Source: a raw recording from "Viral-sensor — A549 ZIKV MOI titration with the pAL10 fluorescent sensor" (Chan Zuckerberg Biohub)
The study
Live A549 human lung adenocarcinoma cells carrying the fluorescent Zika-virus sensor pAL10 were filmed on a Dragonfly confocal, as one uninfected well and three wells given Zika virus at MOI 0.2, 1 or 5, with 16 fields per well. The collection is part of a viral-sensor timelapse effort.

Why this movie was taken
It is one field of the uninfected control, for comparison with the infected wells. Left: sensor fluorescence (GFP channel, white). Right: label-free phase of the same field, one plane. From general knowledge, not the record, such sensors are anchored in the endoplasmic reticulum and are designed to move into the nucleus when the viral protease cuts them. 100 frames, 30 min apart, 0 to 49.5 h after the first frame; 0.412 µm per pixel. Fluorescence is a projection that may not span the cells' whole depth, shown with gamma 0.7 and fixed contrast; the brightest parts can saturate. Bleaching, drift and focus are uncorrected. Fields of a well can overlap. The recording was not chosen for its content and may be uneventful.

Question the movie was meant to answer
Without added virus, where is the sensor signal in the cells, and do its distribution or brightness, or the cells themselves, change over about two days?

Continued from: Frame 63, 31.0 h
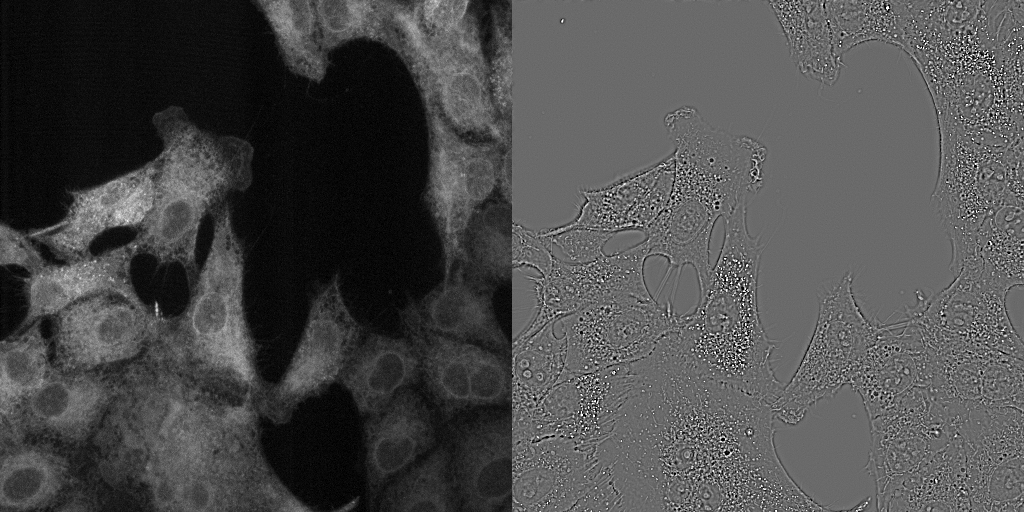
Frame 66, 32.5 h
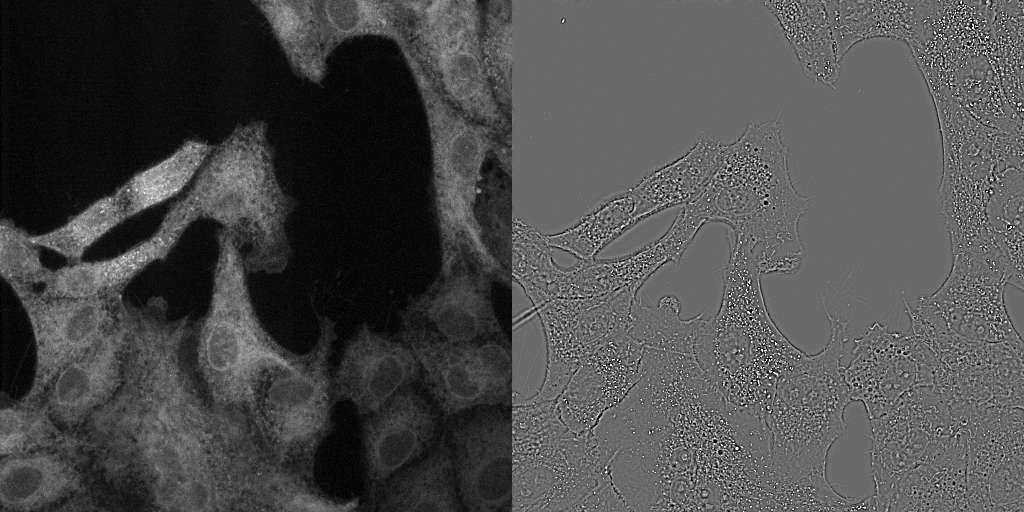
The island's leading cell steers by replacing its lamellae instead of committing to one. Both fork arms have gone by 31.5 h. At 32.0 h it reaches away from the island through a narrow front, and half an hour later it spreads a broad lamella sideways into the gap. Its rear fibres release, and a granular neighbour stretches after it into a long arm, probably pulled through their contact. A last taut fibre linking that neighbour to the multinucleate cell is gone by 32.5 h, when a small ruffle stands at that cell's edge. The neighbour's bright puncta stay discrete as it stretches, favouring vesicles over merely thick ER, though neither is identified.

The right edge cell withdraws its tip and crosses to settle against the newcomer at the island, leaving fibres behind, while the hole below narrows. The two bright bodies line up end to end with a dim junction, again supporting two cells.

Flat nuclei remain rim-bounded without enrichment. The leader's nucleus blurs as its shape changes, so overlying ER is likelier there than cleavage.

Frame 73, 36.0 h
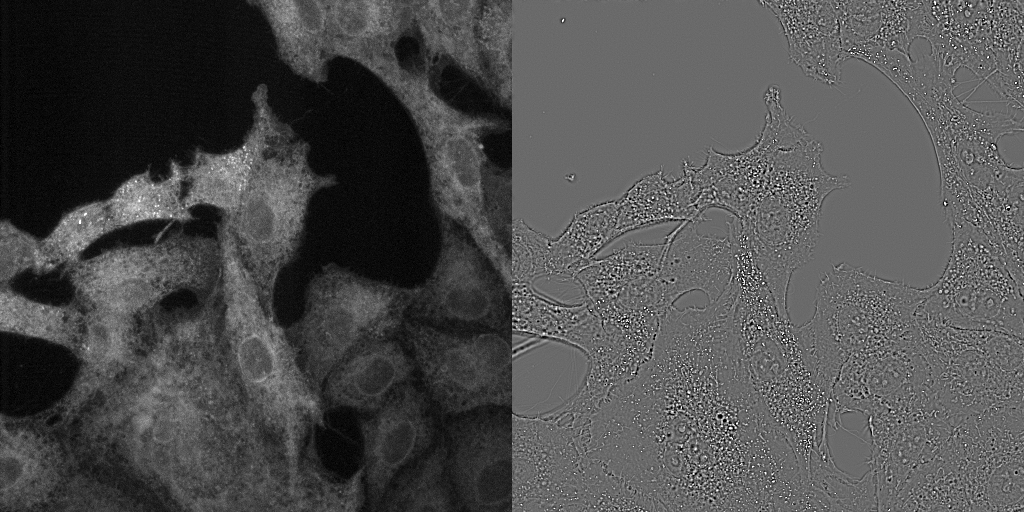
The granular neighbour switches from stretching to detaching, and another cell fills the space it leaves. Its rear lets go of the left-hand cells by 33.0 h, holding only by a tether to the island, and it shortens toward the leader until the tether is gone by 35.5 h. A flat island cell then pushes out a broad, sensor-poor front from 35.0 h and reaches the newcomer by 36.0 h, dividing the hole. Loss of the neighbour's contact probably freed that edge to protrude.

The leader swaps an upward ruffle at 33.0 h for a sideways one at 33.5 h, then spreads. Once pressed against it, the granular neighbour takes over the advance, sending a narrow ruffled tip into the gap by 36.0 h. The right edge cell reaches up toward the leader by 34.0 h, then spreads away along the right-hand cells; contact inhibition is possible.

The leader's nucleus is dark again from 33.0 h, supporting overlying ER over cleavage. Bright puncta persist in the neighbour and stand out in the two bright bodies as all three crowd together, so vesicles or aggregates remain plausible. Their nuclei are hard to judge; flat cells show no nuclear enrichment.

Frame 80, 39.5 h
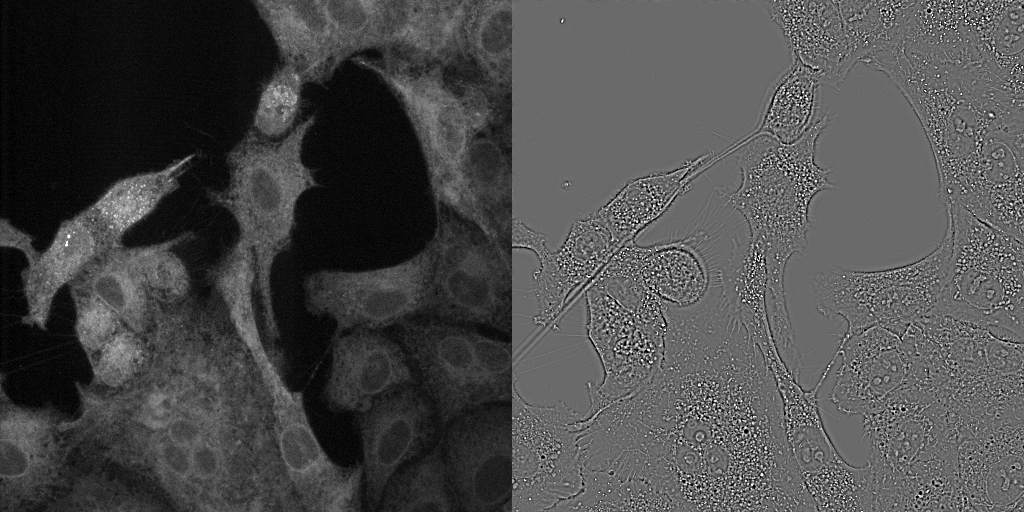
A left-hand island cell divides, and this time cleavage is nearly caught. It withdraws from the cell-free spaces beside it by 37.0 h, rounds by 38.0 h, then appears in phase as two joined lobes at 38.5 h and two compact bodies afterward. The flat cell that had filled the hole reaches upward, pulls into a narrow arm, and by 39.5 h becomes a sphere amid retraction fibres, probably entering mitosis.

The granular neighbour, its tips reaching ahead, meets the upper group by 38.0 h with the leader close beside it, bridging the gap. The leader then pulls back, leaving the neighbour as a compact link; a strand still joins it to the two bright bodies although its sensor-filled connection breaks, probably because ER withdraws from a tether under tension. The newcomer's body moves away along the multinucleate cell as its rear thins, enlarging the opening beside it.

The leader and multinucleate cell show dark, rim-bounded nuclei, so sensor still shows no visible relocation; the compact cells are too thick to judge.

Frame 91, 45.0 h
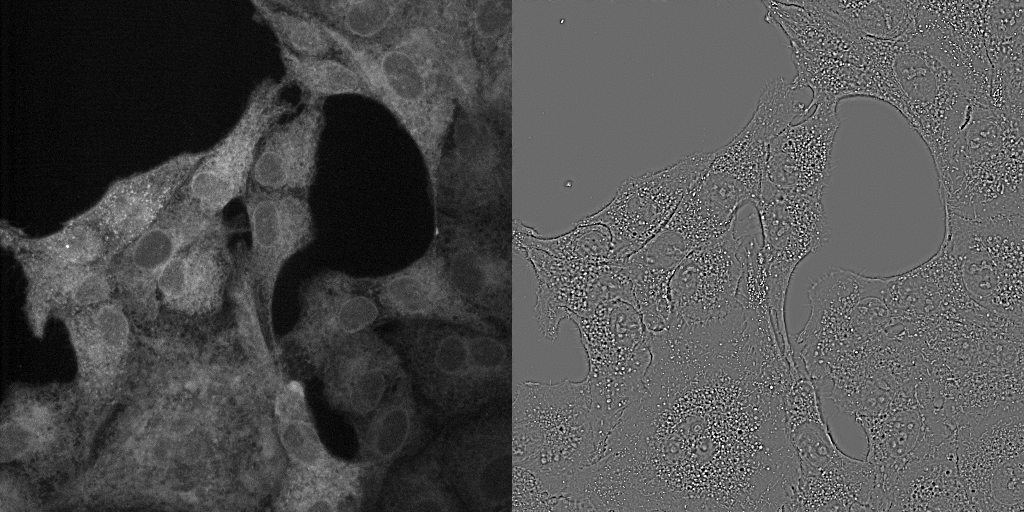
A wave of divisions turns the thin bridge into a broad sheet of cells. The rounded former hole-filling cell gives two bright bodies by 40.5 h, confirming its suspected mitosis. The leader is a sphere amid retraction fibres at 40.0 h and two bodies at 40.5 h, which respread and settle side by side with a clear border by 43.0 h. The cell at the gap's right edge rounds around a sensor-free centre at 40.5 h, probably its chromosomes, and half an hour later is two bodies still joined by a narrow bridge. An upper cell re-bridges the gap by 41.5 h, contracts into a blebbing dumbbell at 44.0 h, and is two cells with rim-bounded nuclei by 44.5 h. The granular neighbour also rounds at 40.0 h, held by a fan of fibres, but is gone at 40.5 h; it may have come loose, and its fate is unclear.

One bright daughter elongates toward the upper group and reaches it by 45.0 h.

Most respread nuclei stay rim-bounded and darker than the ER, the new daughters' included. A few near the right edge exceed their thin cytoplasm by up to about a fifth, so overlying ER or a little free sensor is possible, but nothing resembles wholesale relocation.

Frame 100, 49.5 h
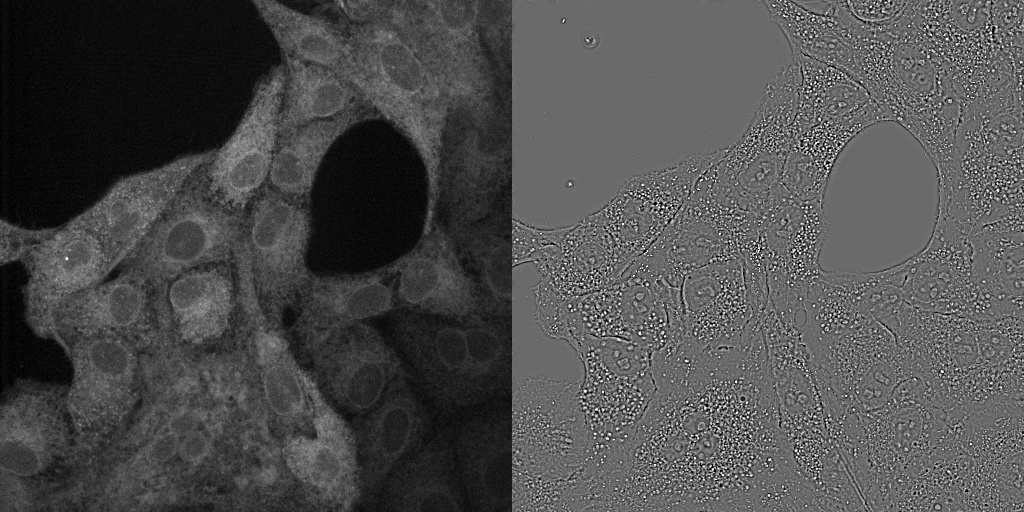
The cells seal the gap's narrow side from its ends while its main opening persists. The lower cleft fills by 47.0 h, and the rest is pinched into a small pore by 48.0 h and nearly closed at 49.5 h. The island's older hole also disappears by 48.0 h. Opposing lamellae need to travel only a short way there. The main opening shrinks from about 3300 to 2500 µm² after 46.5 h, partly because its narrow end is cut off, and becomes rounder with a smooth border. Its edge cells are probably under tension, as concave edges in other epithelia favour purse-string-like movement over crawling (PMC12527913); an actin cable is possible but unlabelled.

The elongated newcomer beside the multinucleate cell keeps an arm up this seam, thickest around 46.0 h, then its sensor-rich part draws back to a bright tip by 49.5 h. No division is clearly visible.

The multinucleate cell again shows clustered, rim-bounded nuclei, and the binucleate cell keeps its dark pair. The bright compact cell packs ER to one side of a dimmer nucleus, and puncta persist in the two bright cells. Sampled flat nuclei carry about 0.75 to 1.2 times the signal of their surrounding cytoplasm, highest where cells are thin, so slight free sensor remains possible. Migration, crowding and division over two days produced no clear nuclear relocation, making this a useful uninfected baseline.

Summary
These uninfected A549 cells hold pAL10 mainly in an ER-like mesh and nuclear rim while they migrate, divide and join into a sheet. At 0 h, separate islands border open space. From 17 to 32.5 h, cells cross it by building and replacing lamellae. Touching cells often turn away (17.5–23 h), as contact inhibition predicts, but later some follow one another while still attached (27–28.5 h). Rounding followed by two compact cells marks divisions, notably at 8.5–10 h, 18–19 h, 21.5–24 h and 38–44.5 h; joined daughters are caught at 38.5 and 41 h. One cell stays round from 22 to 25.5 h, blebs violently, and respreads as a binucleate cell by 29.5 h. New cells and arrivals widen the bridge, and its narrow cleft is nearly sealed by 49.5 h, leaving a smooth-edged, rounded opening.

The sensor redistributes with cell shape. ER probably thins as cells spread, stacks over nuclei as they contract, and lags behind sensor-poor lamellae. Dark, rim-bounded nuclei reappear after several divisions, so mitosis leaves no visible lasting nuclear pool.

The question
The movie answers it well for location. Sensor is cytoplasmic, ER-like and perinuclear at 0 h, and remains so through migration (20, 27 and 32.5 h) and crowding (49.5 h). Nine sampled flat nuclei at 49.5 h carry 0.75 to 1.2 times the signal of their surrounding cytoplasm. In an MOI 5 field of the same experiment, many nuclei far outshine their cytoplasm by 19.5 h, about fourfold in two sampled cells. No resolvable flat cell here approaches that. A little free sensor in thin cells remains possible, and rounded cells cannot be judged.

Brightness falls: the typical signal over cell area drops by about a quarter, mostly in the first 4.5 h, and the brightest parts drop by about 40% over the movie. Two other fields of this well also dim, so the fall is shared, but spreading, division, turnover, bleaching and lower expression cannot be separated. The cells themselves clearly change in number, shape and contacts. This one field cannot give a false-positive rate.

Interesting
1. One large cell is multinucleate from 0 to 49.5 h and is not seen dividing, while another becomes binucleate after at least 3.5 h of rounding. Failed cytokinesis is the likeliest route for the second and could explain the first, though fusion is possible. I am fairly confident of the outcome, less of the cause; chromosome misalignment can delay mitosis in other cells (PMC9066052). DNA, membrane and tubulin labels would test this.

2. Contact seems to repel migrants at 20–23 h but guide them at 27–28.5 h, so adhesion or tension may set the outcome. In neural crest, losing E-cadherin helps switch on repulsion (PMC4552721). My confidence is moderate for repulsion and low for a switch. Comparing repolarization after contact with isolated cells, then perturbing E-cadherin or myosin, would test it.

3. A few bright cells carry discrete sensor puncta that persist through stretching and crowding, from about 31 h to the end. Lysosomes taking up ER, Golgi vesicles or aggregates of overexpressed sensor could produce them. My confidence that they are not just thick ER is moderate. Lysosome and Golgi dyes, and comparison with cells expressing less sensor, would separate these explanations.

